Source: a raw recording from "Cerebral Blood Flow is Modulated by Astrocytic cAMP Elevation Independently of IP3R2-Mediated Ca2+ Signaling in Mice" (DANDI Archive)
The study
Astrocytes wrap the brain's blood vessels. The authors ask whether raising astrocyte cAMP changes vessel diameter, and whether that needs calcium release through the IP3 receptor type 2. In test mice, cortical astrocytes express bPAC, a bacterial enzyme that makes cAMP under blue light.

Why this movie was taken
It is one of many recordings, from a control mouse (comparison group for the bPAC mice) given a 200 ms blue-light pulse; it was not chosen for what it shows and may be uneventful. Female, 10 weeks, ketamine-xylazine anaesthesia; somatosensory cortex seen from above with a one-photon macroscope. Left: fluorescence of a red astrocyte calcium indicator, brighter when calcium rises; vessels are dark and single cells are not resolved. Right: smoothed brightness change from the first 14 s (mid-grey none, white brighter, black dimmer; -20% to +20%). Blue light is on from 14.2 to 14.4 s; an even flash then is light leaking into the camera. Clip 0 to 89.4 s, 150 frames about 0.6 s apart, each averaging 3 raw frames; an excerpt of a longer recording. Blood volume, movement and bleaching also change brightness; motion and bleaching are not corrected. Spatial scale not recorded.

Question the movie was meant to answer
In a control mouse, does the indicator's brightness change after the blue-light pulse, and if so when, where and in which direction?

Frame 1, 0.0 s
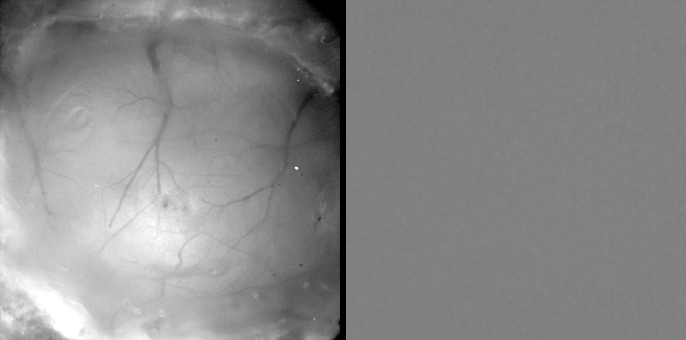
The somatosensory cortex lies quiet before the blue-light pulse, its astrocytes holding calcium near their own baseline: the change map is almost uniformly mid-grey. That map is referenced to the first 14 s, so it can show stability but not absolute calcium. The glow is the pooled output of many astrocytes carrying the calcium indicator, and its unevenness probably reflects expression and illumination more than calcium. Surface vessels branch across the tissue as dark trees, because blood carries no indicator and haemoglobin absorbs light; this view alone does not tell arteries from veins.

Astrocyte endfeet ensheathe the vessels within the cortex. In other work, G-protein-coupled receptors on astrocytes drive IP3 production, and IP3 receptor type 2 releases calcium from the endoplasmic reticulum; noradrenaline is a strong trigger. Xylazine suppresses noradrenaline release, and ketamine-xylazine anaesthesia is known to dampen astrocyte calcium signalling, which probably favours this calm state.

In bPAC mice, the pulse would make astrocytes produce cAMP. This control tests what light does without that bPAC-driven rise, including through heating, sensory or vascular responses. Because blood absorbs the indicator's light, a dilating vessel could dim the signal without any fall in astrocyte calcium.

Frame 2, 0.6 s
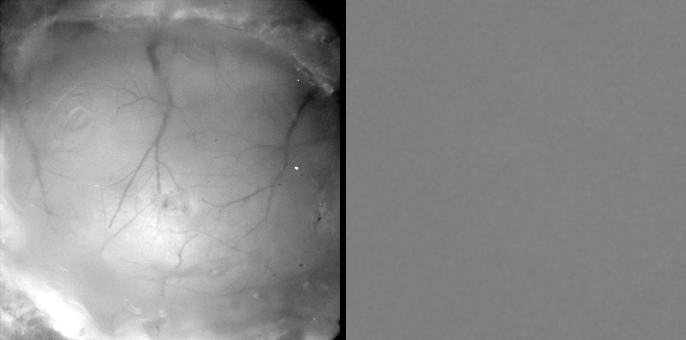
The cortex did not visibly change over this first 0.6 s: the astrocyte population holds its pooled calcium level, with the change map still an even mid-grey and only fine noise, and the surface vessels keep the same course and apparent width. This is a short stretch of baseline, still more than 13 s before the blue-light pulse. It is brief even by astrocyte standards, since in other work their calcium rises usually build and fade over seconds, so it says little about how often spontaneous events occur here. It does show that no sudden, widespread calcium surge or blood-volume shift was under way. Small events confined to single cells or endfeet could still be hidden, because this view averages over many astrocytes.

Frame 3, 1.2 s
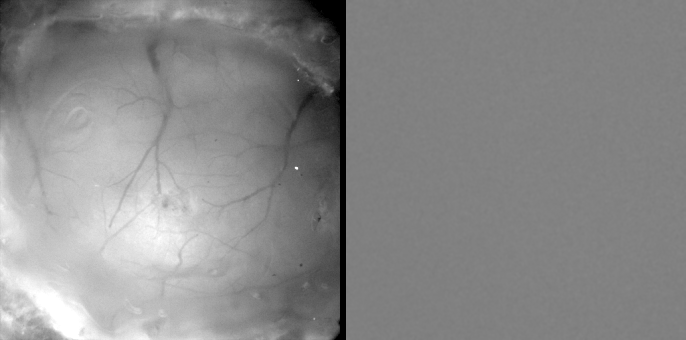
The astrocytes did not visibly change their pooled calcium between 0.6 and 1.2 s: the change map stays an even mid-grey, and its faint mottling is no larger than the noise between neighbouring frames. The surface vessels also keep their course and apparent width, so neither a widespread calcium rise nor a large shift in blood volume has begun, still 13 s before the pulse.

A steady level need not mean inactive cells. Astrocytes continually pump calcium back into the endoplasmic reticulum and out across the plasma membrane, balancing leak and small releases, so a flat pooled signal probably reflects that balance. Heartbeat and breathing also pulse the cortical blood volume, but each frame averages about 0.6 s, which would blur the heartbeat in particular.

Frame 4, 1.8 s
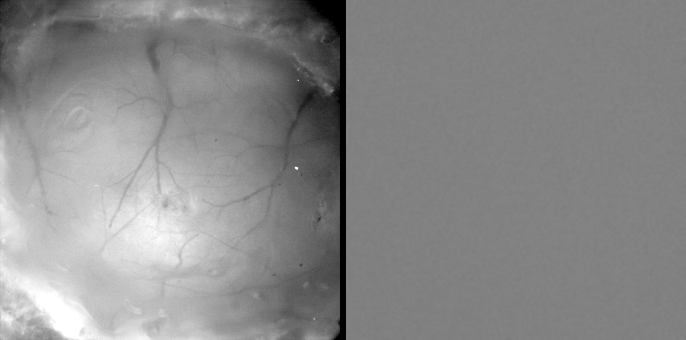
The astrocytes again held their pooled calcium steady from 1.2 to 1.8 s: even where the change map differs most between the two moments, it shows only fine grain with no patch that grows or spreads. The surface vessels keep their course and apparent width, so neither a broad calcium rise nor a large change in blood volume is under way, more than 12 s before the blue-light pulse.

The arteries could still be changing too slowly to notice here. In other work, the smooth muscle of cortical arterioles contracts and relaxes spontaneously about once every 10 s, a rhythm called vasomotion, and 1.8 s covers only a fraction of one such cycle. The rest of the baseline is therefore needed to learn how much this cortex drifts on its own before any later change is credited to the light.

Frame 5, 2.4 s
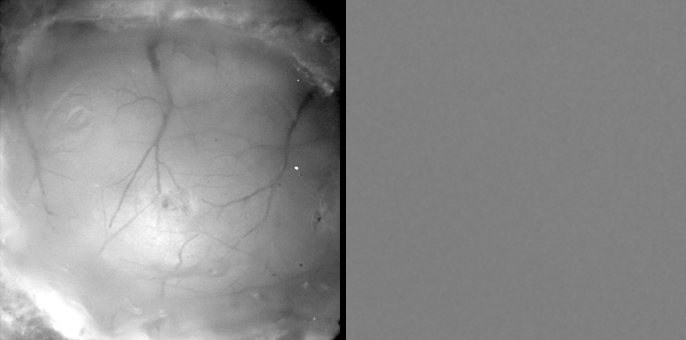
The astrocytes show no calcium event between 1.8 and 2.4 s: the change map keeps its fine, patternless grain, and any overall shift toward dimmer is so slight and even that it cannot be told from frame-to-frame flicker. The surface vessels also keep their apparent width and course, so no large change in blood volume is visible, almost 12 s before the blue-light pulse.

Space helps as much as time in judging such a flat signal. Neighbouring astrocytes are coupled by gap junctions, and in other work calcium rises can spread between them through IP3 passing across these junctions or through released ATP. A local wave of that kind would probably appear as a patch with a moving edge, and none is present. A small shift shared by the whole field would more likely come from breathing, blood volume or the lamp.

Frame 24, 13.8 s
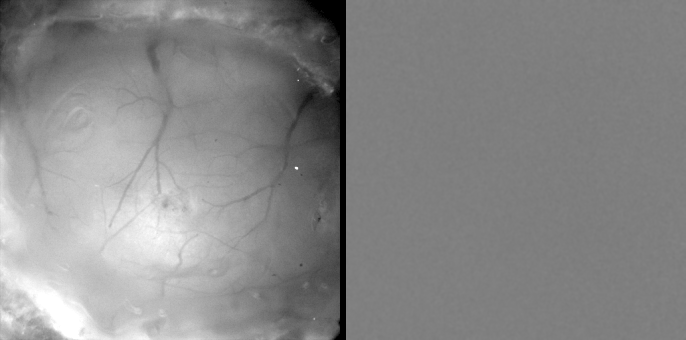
The cortex reaches the last moment before the blue-light pulse with no calcium event since 2.4 s, but it is not perfectly steady: it has dimmed by about a third of a percent, from roughly 0.2% above its 14 s mean in the first seconds to 0.15 to 0.2% below it now. The loss is about 0.04% per second in the central tissue and almost absent in the far corners of the field. Bleaching of the indicator is the simplest cause, though slowly filling small vessels or a slight fall in resting astrocyte calcium would look the same. It matters because some dimming was under way before any blue light.

No patch brightens or spreads during these seconds, so no sizeable group of astrocytes raised its calcium together; events in single cells or endfeet would still be averaged away. The surface vessels keep their apparent width and leave no trace in the map, so any vasomotion is too weak to see. Paired bright and dark vessel edges are also absent, which argues against the brain having shifted.

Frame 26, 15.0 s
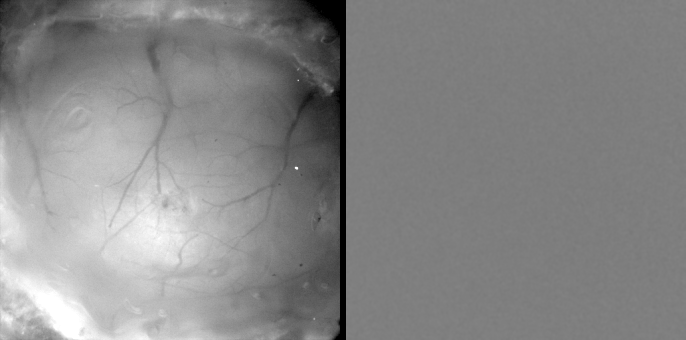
The astrocytes come through the blue-light pulse with their pooled calcium apparently unchanged: the map brightens by a few percent across the whole field at 14.4 s, then is back to even mid-grey at 15.0 s. That rise is leaked light rather than calcium, because it appears everywhere at once, extends beyond the brain to the surrounding rim, and is gone within a frame. In other work, astrocyte calcium rises usually take seconds to build and fade. Some red calcium indicators based on mApple also brighten by themselves under blue light, but no such after-effect is left here.

The surface vessels keep their apparent width and leave no trace in the map, so no fast change in blood volume has followed the light. It is still early: arterioles usually need about a second or more to dilate visibly, and receptor-driven IP3 signalling in astrocytes is often slower, so a delayed response remains possible.

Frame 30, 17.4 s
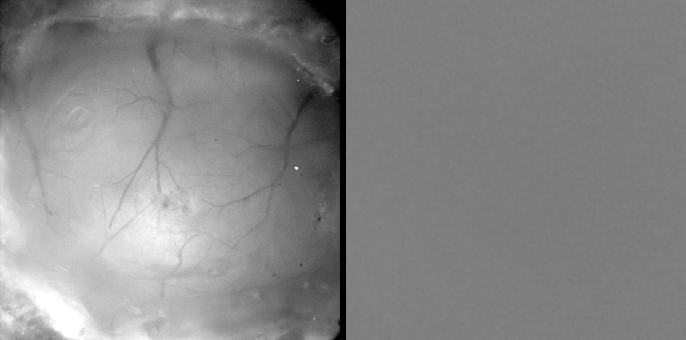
The astrocytes still show no calcium response about 3 s after the blue-light pulse: from 15.0 to 17.4 s the change map stays an even mid-grey, and its faint unevenness is no larger than the flicker between neighbouring frames. The surface vessels keep their apparent width and leave no trace in the map.

This interval tests the faster indirect effects of light. In other work, when nearby neurons become active, arterioles begin to dilate within about a second and blood volume often peaks a few seconds later; brief light can also dilate vessels directly, probably by warming the tissue or acting on their smooth muscle. Either route should dim the cortex as haemoglobin accumulates, and no such dimming is visible. Any early vascular response is therefore too small or too local to see here. Slower astrocyte signalling, such as a delayed noradrenaline-driven calcium rise, is not yet excluded.

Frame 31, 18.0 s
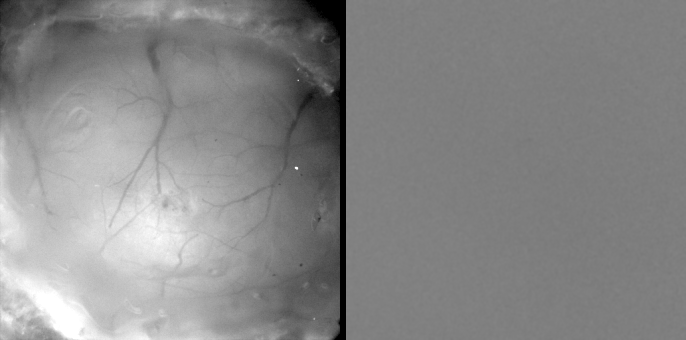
The astrocytes keep their pooled calcium level between 17.4 and 18.0 s, now almost 4 s after the blue-light pulse: the change map stays an even mid-grey, and even where it differs most between the two moments it shows only shifting fine grain. The surface vessels keep their width and course, so no visible change in blood volume has joined in.

The useful comparison is with what bPAC would be doing by now. In other work, the enzyme stays active for some seconds after light ends, and the cAMP it makes lingers until phosphodiesterases break it down, so a cAMP-driven effect could still be building at this stage. This control should lack that source, and its cortex so far gives no sign that light alone produces a comparable early signal. Local endfoot events and slower responses remain open.

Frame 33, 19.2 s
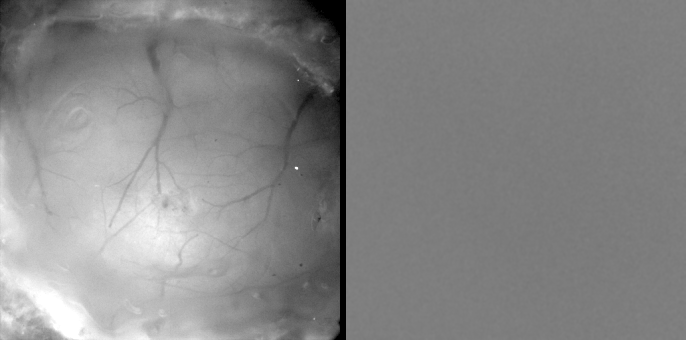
The astrocytes show no clear calcium response between 18.0 and 19.2 s, now about 5 s after the blue-light pulse. The change map is at most a trace dimmer across the whole field, a shift too small and even to separate from frame-to-frame flicker, and no patch or vessel outline emerges. The surface vessels keep their apparent width.

If that trace of dimming persists and deepens, it would be worth explaining, because several processes could produce it. A slow rise in blood volume would absorb more of the indicator's light, and bleaching would lower the signal steadily. A true fall in astrocyte calcium would need clearance by pumps to outrun release and entry. Blood volume would probably follow the vascular pattern to some degree, whereas bleaching should continue as a gradual trend. For now, none of these is established.

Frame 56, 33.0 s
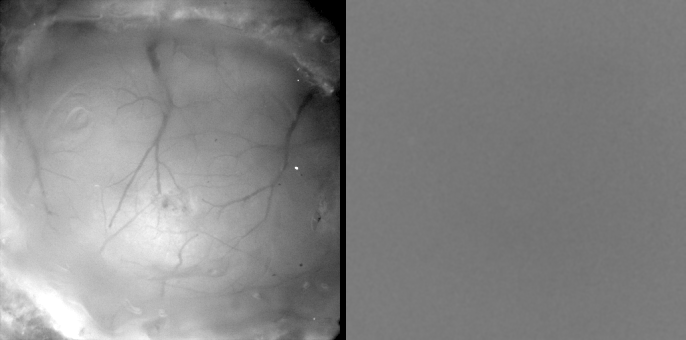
The cortex has dimmed slightly but persistently by 33.0 s, almost 19 s after the blue-light pulse, so the trace suspected at 19.2 s was the start of a real decline. The change map is about 1.6% below baseline in the central tissue and 0.6 to 0.8% below on the non-brain rim, and holds there from 30.6 to 33.0 s. The dimming is broad and stronger centrally, with no moving edge or patch.

The pace has changed: the centre now loses about 0.09% per second, roughly twice its rate before the pulse, and the steepening falls somewhere between 14 and 21 s. A bleaching process running at one constant rate would not do that by itself. Arterioles relaxed by the light could fill small vessels and absorb more of the indicator's light; in untreated mice under this same anaesthesia, blue light alone dilates arterioles without raising astrocyte calcium (PMC5290324). Yet the larger surface vessels keep their width, and the rim, which has no cortical astrocytes, has begun to dim too, so a weakening lamp or scattered light probably contributes. The astrocytes show no widespread calcium rise, and a calcium fall is not established. The timing alone does not make this a light response.

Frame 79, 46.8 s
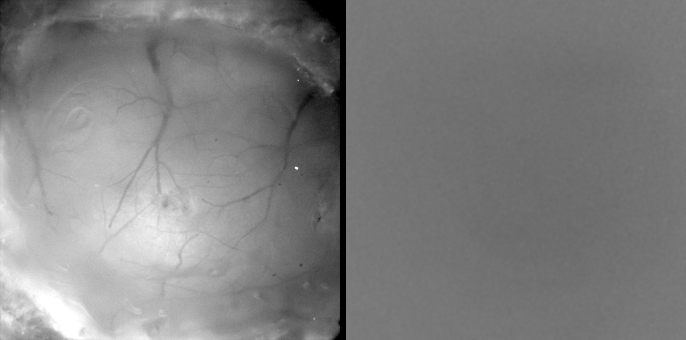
The cortex has dimmed further by 46.8 s, over 32 s after the blue-light pulse: the change map now sits roughly 2 to 3% below baseline across the central tissue, less toward its margins, and the loss has almost paused since about 44 s. The astrocytes show no widespread calcium rise and no wave edge.

One small area stands apart: the mottled spot near the centre has fallen about 0.3% less than the tissue around it. It may be altered tissue or an old injection site, where less indicator relative to stable background light would mean less to bleach.

The slow deepening favours a continuing drift over a brief light-evoked vascular response, which in other work would usually peak and recover within this time. Bleaching fits well, and should be strongest where the excitation is brightest, perhaps in the central cortex; because the map shows fractional change, indicator abundance matters only relative to unbleached background. A slow rise in capillary blood volume as anaesthesia or breathing changes remains possible, although the surface vessels keep their apparent width. A gradual fall in resting astrocyte calcium cannot be excluded either, because this single signal does not separate these causes.

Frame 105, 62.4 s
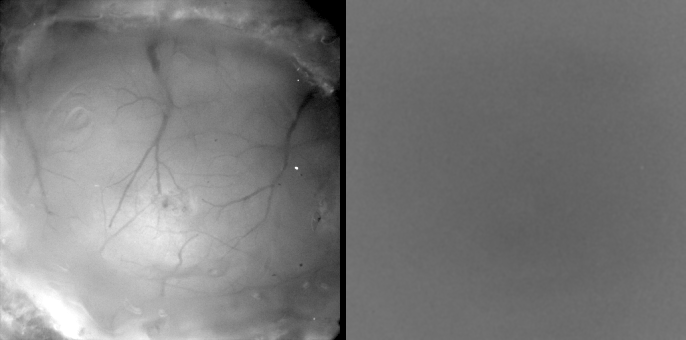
The cortex keeps dimming, 48 s after the blue-light pulse, and it has done so unevenly: it barely changed until about 51 s, then fell at over 0.1% per second to about 4.3% below baseline in the central tissue. The non-brain rim dropped with it, by about 1.1% while the centre lost about 1.7%. Astrocyte calcium and cortical blood should not act directly in bone, so much of this faster spell was probably a weaker lamp or another change shared by the whole field, with scattered cortical light adding to it.

The astrocytes show no widespread calcium rise or wave edge. What remains centrally after that shared part still deepens gradually, without recovering, which fits bleaching better than a brief light-evoked dilation. A central maximum could simply reflect brighter excitation there. Slowly filling capillaries, probably following anaesthetic depth or blood carbon dioxide, could give a similar diffuse loss, even with surface vessels of unchanged width. A slow fall in resting astrocyte calcium also remains possible.

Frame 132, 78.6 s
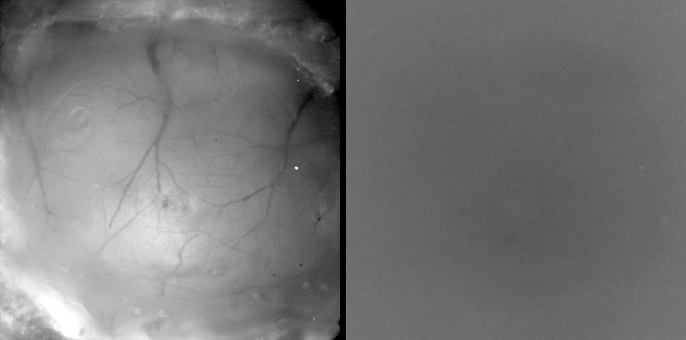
The cortex continues its slow dimming, now 64 s after the blue-light pulse: the change map sits about 5% below baseline in the central tissue and less toward the margins, holding there within flicker from 76.2 to 78.6 s. The decline has slowed again, to about 1% over these 16 s, with the non-brain rim losing less than half as much. The astrocytes show no widespread calcium rise.

The surface vessels keep their apparent width, and along them the signal has fallen about 0.1% less than in the tissue beside them, a trace seen only by averaging along their length. That is what bleaching should give: light over a vessel includes more stable background and less indicator. Dilating surface vessels would tend to do the opposite, darkening their edges. Filling of capillaries too small to see is not excluded.

The small patch over the mottled spot near the centre now dims about half a percent less than its surroundings. Less indicator relative to stable background would spare it in the same way; fewer perfused capillaries or less responsive astrocytes there could do so too, so it does not settle the cause.

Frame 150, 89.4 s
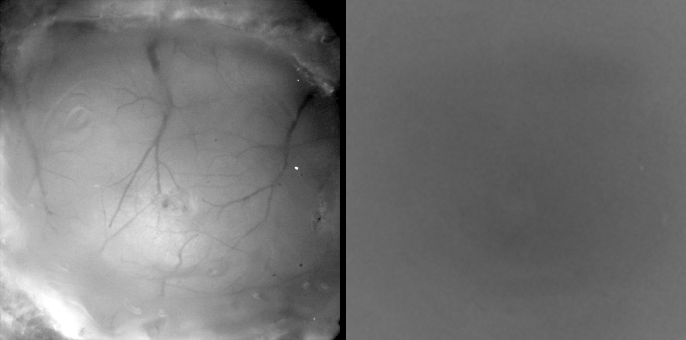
The cortex ends the clip still dimming slowly, 75 s after the blue-light pulse: the change map reaches about 6% below baseline in the central tissue and 4 to 5.5% elsewhere in the cortex, and holds there within flicker from 87.0 to 89.4 s. The astrocytes show no widespread calcium rise or travelling wave. The surface vessels keep their apparent width, and the less-dimmed patch near the centre persists.

The bone and rim around the cortex sit about 3% below baseline, half the central loss. Astrocyte calcium or cortical blood volume should not act directly there, so bleaching of background fluorescence, a weakening lamp or scattered cortical light probably contributes. The stronger central loss could still include capillary filling or a slow calcium fall.

For this control, then, the only abrupt change was the leak flash, followed by a gradual, broad dimming without recovery. Its pace was uneven and steeper than before the pulse, so a small light effect is not strictly excluded, but the drift should be accounted for before any slow dimming in bPAC mice is credited to cAMP. No calcium event covering many cells and changing brightness locally by about 1% for several seconds occurred in the clip; single-cell and endfoot events remain untested.

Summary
Cortical astrocytes wrap vessels with endfeet. In other work, they release calcium from the endoplasmic reticulum through IP3 receptors, often when noradrenaline acts on them. Here their indicator reports many cells pooled, and blood can dim it by absorbing light. From 0 to 13.8 s, the cortex dimmed by only about a third of a percent, with no patch or wave of calcium. The pulse brightened the whole field, including the non-brain rim, by 3–4% at 14.4 s. This was gone by 15.0 s, so it was leaked light. No rise or abrupt dimming followed. Instead the cortex dimmed slowly, centrally by about 1.6% at 33.0 s, 2.6% at 46.8 s and 6% at 89.4 s, without recovery. The pace was uneven: about 0.04% per second before the pulse, twice that from around 18 s, a pause near 44–51 s and a faster spell until about 64 s that the rim largely shared. Surface vessels kept their apparent width. Bleaching plus a shared drift, perhaps of the lamp, is the simplest explanation, but slow capillary filling or falling astrocyte calcium could contribute.

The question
The indicator's brightness changed after the pulse, but no change can be credited to the light. The 14.4 s flash was leak. By 17.4 s the cortex was within about 0.4% of baseline; a broad decrease was clear by 33.0 s and grew to 89.4 s, strongest centrally and about half as large on the rim. The decline did steepen between 14 and 21 s, so timing alone leaves a small light effect open. Three things argue against it: the rim steepened too; nothing peaked or recovered; and the same mouse, given a pulse five times longer, ended with the same 6% loss, without a clear steepening at the pulse. Other control mice drifted down by about 2.5 to 6%, mostly already before their pulses. The movie answers clearly that no large, widespread calcium rise occurred, and only partly whether light had a slow or small effect. Without a no-light run it cannot separate bleaching, blood volume and calcium.

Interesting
First, the central cortex dimmed more than its margins. Brighter excitation there could bleach more indicator, or capillaries could be filling. In untreated mice under ketamine-xylazine, blue light can dilate arterioles without raising astrocyte calcium (PMC5290324). Here three surface branches kept their width to within about 2%, and vessels dimmed a trace less than the tissue beside them. I favour bleaching, with moderate confidence. No-light recordings at different excitation powers, plus reflectance imaging of haemoglobin, would separate them.

Second, a small patch over the mottled spot near the centre lagged its surroundings gradually, by about 0.3% at 46.8 s and 0.6% at the end; the same spot is spared in this mouse's other recording. It may be altered tissue with less indicator relative to stable background, or with fewer perfused capillaries. The difference is measurable but its cause is a guess, with low confidence. Histology for indicator, GFAP and vessels, and repeat imaging, could test it.

Third, neither travelling calcium waves nor strong vasomotion appeared; rhythms near 0.1 Hz stay below about 0.1% in the central cortex. Ketamine-xylazine probably quiets astrocytes by lowering noradrenaline, but pooling could hide single-cell events. Confidence is moderate for the absence of large events and low for the cause. Awake imaging and two-photon imaging of endfeet would test this.

